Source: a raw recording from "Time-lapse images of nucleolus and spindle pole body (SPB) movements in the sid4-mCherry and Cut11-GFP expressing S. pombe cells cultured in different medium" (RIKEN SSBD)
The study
Live yeast expressing Cut11-GFP and a red marker were grown in five media (YEA with 3% glucose, taken as the reference; YEA with 0.04% glucose; YEA with 3% glucose and NH4Cl; EMM; EMMG) to ask how nutrients affect movements in the nucleus. Each medium was imaged on a single day.

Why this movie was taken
It is one of four EMMG fields listed (minimal medium, glutamate as nitrogen source by the standard recipe). Green: Cut11-GFP, nuclear envelope. Magenta, taken about 5 s after green: listed as Sid4-mCherry (spindle pole body), but the dataset is named 'nucleolus' and the labelled body is about 1 µm wide, so it is probably nucleolar; its identity is uncertain. Overlap is white. Spinning-disk confocal; each frame is a maximum projection of 41 planes 0.2 µm apart, lightly smoothed, so depth is lost and envelopes can look like mottled discs. Contrast is fixed; bleaching and drift are not corrected. 0.16 µm per pixel; 59 frames, 30 s apart, 0 to 29.0 min. Sixteen wholly black frames are missing files, not events. No stimulus is recorded; temperature and time in the medium are unknown.

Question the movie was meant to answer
How, if at all, do the nuclear envelope and the red-labelled body move or change shape in cells grown in EMMG?

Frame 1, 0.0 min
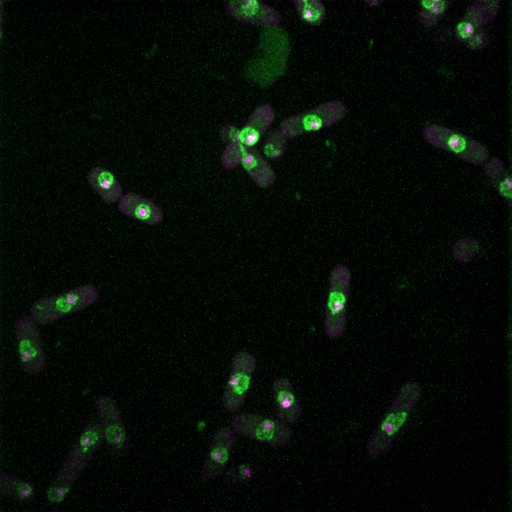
These are fission yeast, rod-shaped cells that each normally carry one nucleus near mid-cell. Cut11 is a transmembrane nucleoporin, so Cut11-GFP outlines the envelope through its pores; in other work it also gathers at the spindle pole bodies in mitosis. In interphase, microtubule bundles attached to the envelope push against the cell ends, centring the nucleus and sometimes deforming it [PMC6829894]. Mitosis is closed: the envelope stays around the chromosomes, elongates with the spindle and splits in two. The red-labelled body fills a broad patch at one side of most nuclei, which suits a nucleolus better than a compact spindle pole body. The movie asks how envelope and body move and change shape in EMMG.

Most cells look to be in interphase, with one roundish, pore-studded nucleus and one body inside or against its envelope. Shape already varies: one nucleus in a long cell is stretched along the cell axis. In the central cluster one cell is in late mitosis, its two small nuclei joined by a thin process of envelope that passes beside a brighter neighbour's nucleus. At lower left, two nuclei lie far apart in what looks like one long cell, probably after nuclear division; the upper one still carries a small pore-rich bud on the side facing its sister, perhaps the last of its bridge. The diffuse, ring-less cell near the top is probably dead.

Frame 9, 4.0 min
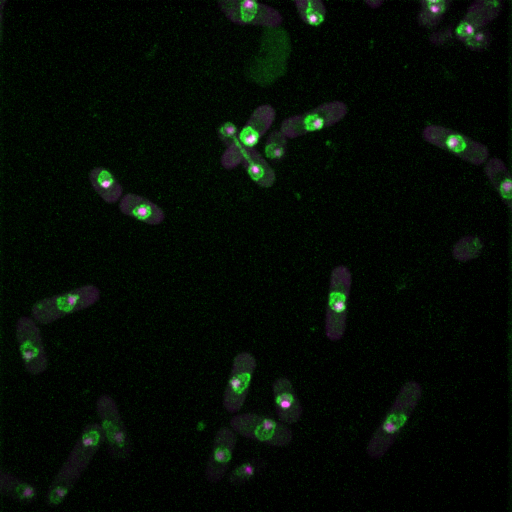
The central cell is in late anaphase: a thin bridge of envelope joins its two daughter nuclei, and they move apart along the cell's long axis by about 3 µm in 4 minutes, a little more than one daughter-nucleus diameter (about 2.6 µm). The steady lengthening, about 0.7 µm per minute, suits anaphase B, in which sliding antiparallel microtubules elongate the spindle, though microtubules are unlabelled here. Both daughters travel, so the spindle is pushing its two ends toward opposite cell tips. Cut11-GFP still runs unbroken along the bridge, as expected in closed mitosis.

Each daughter has its own red-labelled body, the far one becoming clear by 2.5 min. The bodies lie centrally or on the bridge side rather than at the leading edges, where spindle poles would sit, which favours a nucleolar identity.

The two far-apart nuclei at lower left hold a spacing of about 9.3 µm with no visible bridge, and the pore-rich bud on the upper one shrinks and is gone by 2.5 min, probably taken back into its envelope, consistent with recently completed division. Most other nuclei stay in place while their outlines flex modestly, probably under microtubule forces.

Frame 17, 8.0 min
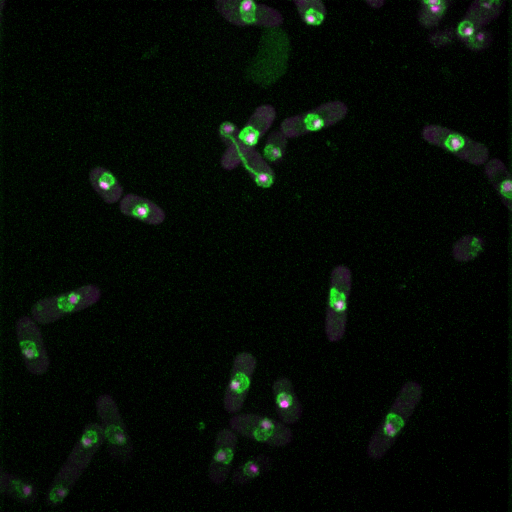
The dividing cell near the centre is still in anaphase B, and its spindle now seems to be running out of room. Its daughter nuclei end roughly a quarter farther apart than at 4 minutes. Nearly all the movement is by the daughter that still had free cytoplasm ahead of it; its sister was already close to its cell tip and hardly shifts. The envelope bridge stays fairly straight until 6.5 min, then is clearly bowed by 8 min. A spindle that keeps lengthening while both nuclei are blocked by the cell ends would probably buckle this way, though slack membrane around a disassembling spindle could also bend. Cut11-GFP still runs along the bridge with no clear gap, so the daughters do not yet look separated. The moving daughter's body lies toward the bridge, again more like a trailing nucleolus than a leading spindle pole.

Interphase nuclei keep changing shape in place: the stretched one in the long cell at lower right becomes rounder, as if a microtubule force had eased, while the nucleus in the upright cell right of centre lengthens slightly.

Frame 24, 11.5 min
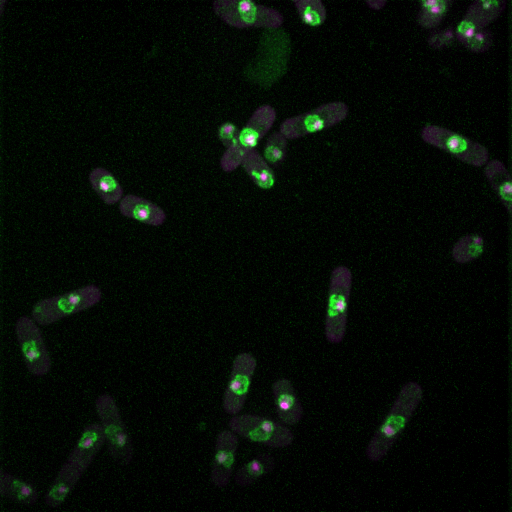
The dividing cell now cuts the envelope bridge between its daughter nuclei, completing nuclear division. Cut11-GFP still traces the whole bridge at 9 min, when the daughters have stopped separating, but by 10 min the line has a gap near the middle and by 10.5 min it is in pieces. The stub on the lower daughter then shortens toward its nucleus, while a few pore-bearing remnants stay near the upper daughter and in mid-cell. In other fission yeast work, pore complexes in the midregion are dismantled, the membrane opens there and the spindle disassembles [PMC11148042], while Les1 stalks seal the cut edges [PMC9018073]. Gaps in Cut11-GFP fit this, though they could show pore loss slightly before membrane separation. The daughters hold their spacing, closing by only about 0.3 µm instead of springing together, and each keeps its red-labelled body.

At lower left, where division was already complete, the lower nucleus leaves its cell tip by about half a micrometre between 9 and 10 min, an early step back toward the middle of its half.

In interphase cells, the lower-right nucleus stretches along the cell axis again by about 10 min, and another, left of centre, tapers at 10 to 10.5 min before rounding up by 11 min. Such reversals suit fluctuating microtubule forces on a pliable envelope.

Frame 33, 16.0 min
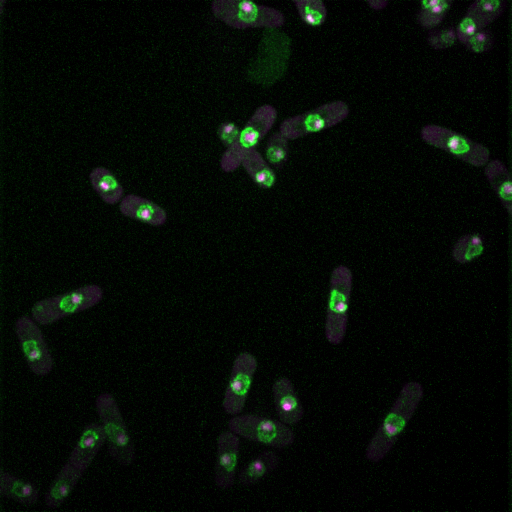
The newly divided cell tidies up its nuclear envelope, and both daughter nuclei become compact. The lower daughter still carries a stub of old bridge at 11.5 min; it is shorter at 12 min and gone by about 12.5 min, probably drawn back into the envelope as membrane tension rounds the nucleus. The remnant near the upper daughter stands off its nucleus at 12 min, touches the envelope at 12.5 min, and is only a slight bump at 13.5 min, so it probably rejoined that nucleus. The smaller mid-cell remnant fades between 12 and 12.5 min without reaching either daughter; its pore complexes may have dispersed or been degraded. The daughters stay near opposite cell ends. The lower one's body still faces the old bridge, as a trailing nucleolus would, but the upper one's now lies toward its cell tip, so the arrangement is not fixed once the bridge is gone.

Interphase nuclei keep flexing without travelling. In the bottom cluster, the nucleus of the horizontal cell goes from elongated to round, and the lower-right nucleus rounds up again. In the upright cell, a lobed nucleus becomes longer, then boxier, with its body now toward the lower end. Probably microtubule pushing shifts here, though nuclear rotation could also move the body.

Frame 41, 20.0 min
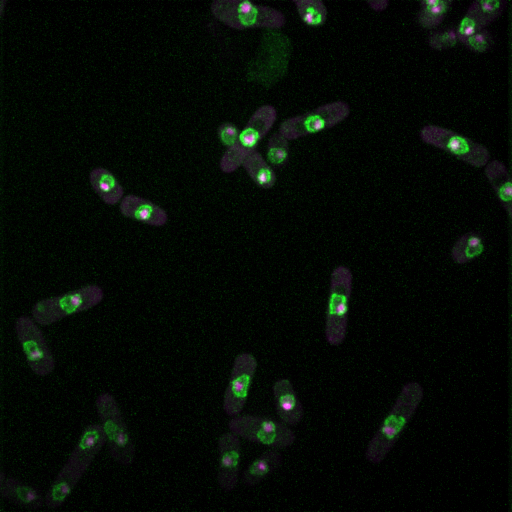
The newly divided cell's lower daughter nucleus settles into an interphase-like form. At 16 min its envelope is uneven, with the red-labelled body on the old-bridge side; by 18.5 min the envelope is a rounder ring with the body near its centre, and it stays so to 20 min. A little cytoplasm opens between the nucleus and the cell tip from 18.5 min, the nuclear centre having moved inward by about 0.4 µm, so it may be starting to move back toward the middle of its future cell. In other fission yeast work, a post-anaphase microtubule array forms from the division ring at this stage [PMC10914512]; it could help such a return, but no microtubules are labelled here. The body may have relaxed from its trailing position, or the nucleus may have rotated in projection.

Interphase nuclei still deform without travelling far. In the bottom cluster's horizontal cell, the nucleus flattens at 18 min, leaving its body at one corner, then rounds up by 19.5 min. The lower-right nucleus stretches along the cell axis again around 19.5 min. Recovery within about 1.5 minutes suggests brief microtubule pushing against a springy envelope that carries the body along.

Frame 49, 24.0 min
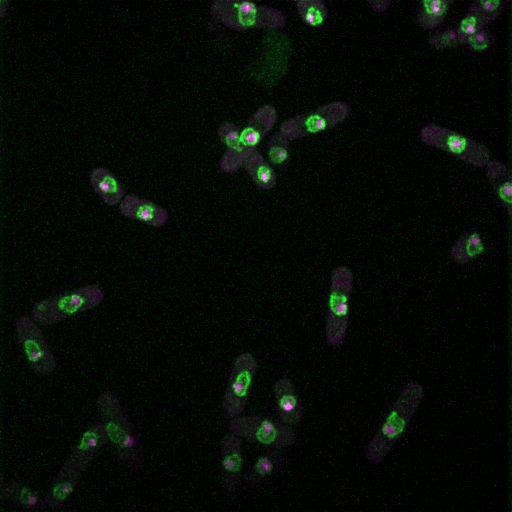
At lower left, the long two-nucleus cell now appears to split in two. A faint transverse line, probably its septum, crosses mid-cell by 23.5 min, and at 24 min the cell is notched and bent there, while its upper neighbour is knocked aside. That neighbour's red-labelled body jumps about 1 µm, so it sits outside the envelope outline recorded 5 s earlier; the whole cell has moved between channels, and this is not extrusion. A septum giving way suddenly under turgor would probably produce such a jolt.

The central divided cell's upper daughter nucleus leaves its cell tip and heads toward the old bridge side. Cytoplasm is already opening behind it at 22 min; the envelope is still round at 23 min, then stretches sharply inward at 23.5 to 24 min, with its body lagging on the tip side. Microtubules probably act here, though tilting could look similar. The lower daughter also pushes out a short inward lobe at 23 min, lost by 24 min.

In the bottom cluster's horizontal cell, the nucleus is drawn to a point along the cell axis by 22.5 min and is round again by 24 min, while the upright neighbour's nucleus stays elongated. Brief microtubule forces explain the first best. A faint second red-labelled spot appears within the horizontal cell's nuclear outline from 22 min.

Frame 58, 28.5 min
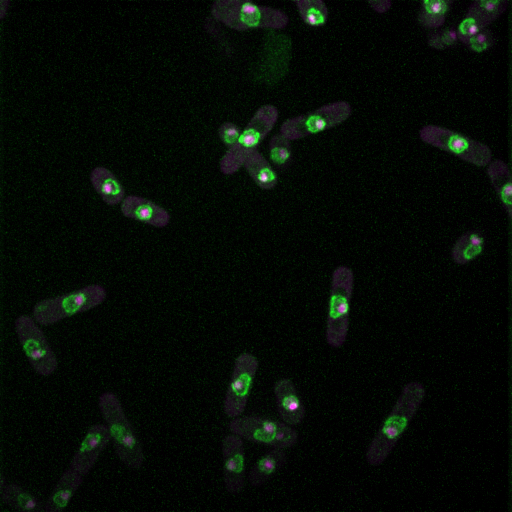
The lower-left cell's two halves settle apart: from 24.5 min it stays kinked at a clear transverse line, its sister bodies lie about 9.3 to 9.5 µm apart instead of 8.3 to 8.7 µm, and the jostled neighbour's envelope has moved over to rejoin its body. Lasting displacement within 30 seconds suits cell separation rather than nuclear movement.

The central divided cell's upper daughter nucleus recoils from its inward stretch and is compact again by 26 min. It does not return to its tip: it stays roughly where it was at 22 min, with cytoplasm behind it.

Interphase nuclei still change shape around a nearly fixed position. At far left, one tapers along the cell axis at 25 min and is rounder by 26 min, consistent with brief microtubule force. In the bottom cluster's tilted upright cell, the envelope shifts and shortens so that the body, first in its lower half, lies in its upper half; nuclear rotation or slippage around a less mobile nucleolus could explain this.

In that cluster's horizontal cell, the faint second red-labelled spot slides about 2.5 µm toward the cell end, leaving the main nucleus's outline by 28.5 min, and a faint Cut11-GFP arc appears beyond it from 26 min. The main body keeps most of its brightness, so an overlapping nucleus entering the imaged depth is likelier than a piece broken off, but neither is proved.

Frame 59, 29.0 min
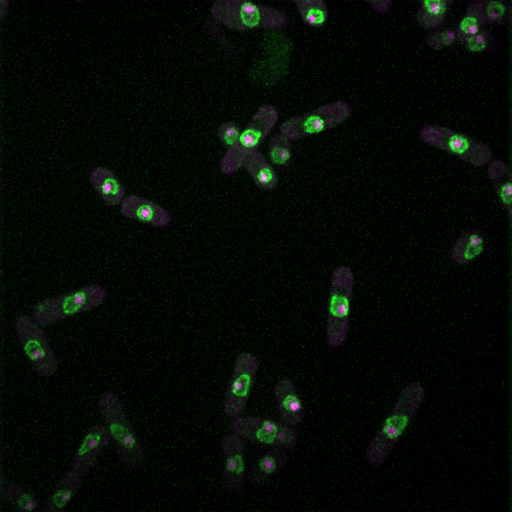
Interphase nuclei make one more small step in their continual flexing, and none travels appreciably along its cell. In the upright cell right of centre, the envelope loses a projecting lower corner and becomes shorter and boxier. In the central crossing cell, one of two small bulges is gone and the ring is rounder, while the other bulge persists. The horizontal cell's nucleus in the bottom cluster is also less flattened. Such relaxation within 30 seconds suits an elastic envelope released from a brief push, probably by microtubules, though rotation in projection could contribute.

The newly divided cell's daughter nuclei are compact and still nearer the cell ends than the middle of their future cells, but each now lies about 0.7 µm farther from its tip than when the bridge broke, so a slow, partial return has taken place.

Over the movie, these EMMG cells show local, mostly reversible nuclear deformation, with the red-labelled body generally staying with its nucleus, one completed closed nuclear division, and the apparent separation of a second, earlier-divided cell. Whether EMMG alters this needs the other media, and the forces and the body's identity remain inferred.

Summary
The fission yeast nucleus is held near mid-cell by forces, probably from microtubules, that its flexible envelope absorbs by deforming. Over 29 minutes, most interphase nuclei stretch, flatten, taper and round up again, often within one or two minutes, while staying nearly in place. Their red-labelled bodies generally stay with them.

One cell near the centre completes a closed mitosis. At 0 min its two nuclei are already joined by an envelope bridge marked by Cut11-GFP. They separate from about 5 to 9.7 µm, first both moving, then mostly one, and stop by 9 min; the bridge bows as they near the cell tips. Between 10 and 10.5 min the Cut11-GFP bridge breaks into pieces, so pore complexes are lost there and the membrane has probably been cut. The lower daughter's stub is gone by about 12.5 min and the upper daughter's remnant merges with its envelope by 14 min. Both daughters round up and keep a body each. The upper one stretches inward at 23.5–24 min and recoils by 26 min, but both end about 0.7 µm farther from their tips, a partial return toward the middle of their future cells.

At lower left, a cell that had already divided its nucleus abruptly bends and appears to separate at mid-cell at 24–24.5 min, jolting its neighbour.

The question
The movie answers this partly. In these EMMG cells the envelope changes shape often and mostly reversibly, with little net travel: the lower-right nucleus is elongated at 0 min and rounder at 8 min, and the bottom horizontal cell's nucleus is pointed at 22.5 min and round at 24 min. Some elongation lasts, as in the bottom cluster's upright cell from 21.5 to 29 min. The body shifts within or along its nucleus but shows little consistent change of its own. Division (0–10.5 min) gives the largest nuclear movements. Projection hides rotation and tilt, and the 5 s channel delay blurs the relation of body to envelope, as when the jolted cell's body seemed to leave its nucleus at 24 min. Microtubules are unlabelled. An EMMG effect cannot be judged from this field; one division in a YEA reference field shows a similar bowed bridge, breakage and retracting stubs.

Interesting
The internuclear bridge bows most at 8 min, by about half a micrometre, when both daughters are near cell tips. The spindle may be buckling as it keeps elongating against the ends. I am fairly sure of the bowing but less sure of the cause, since slack membrane could also bend. Imaging labelled tubulin with Cut11-GFP, in short and long cells, would test it.

Pore-bearing remnants have two apparent fates: one near the upper daughter touches its envelope at 12.5 min and merges, while a mid-cell one fades away. Projection could fake the contact, and the fate of the faded one is unknown. Photoconvertible Cut11, a general membrane marker and autophagy or proteasome mutants could separate these fates.

The daughter nuclei creep back from the cell ends, covering only about two fifths of the distance to the middle of their halves almost 20 minutes after the bridge breaks. Post-anaphase microtubules may be centring them slowly, or actin-dependent forces, which also move fission yeast nuclei [PMC8015250], may contribute. Confidence is low from one division. Tracking many divisions in each medium, with tubulin, actin and septum markers, would test it.

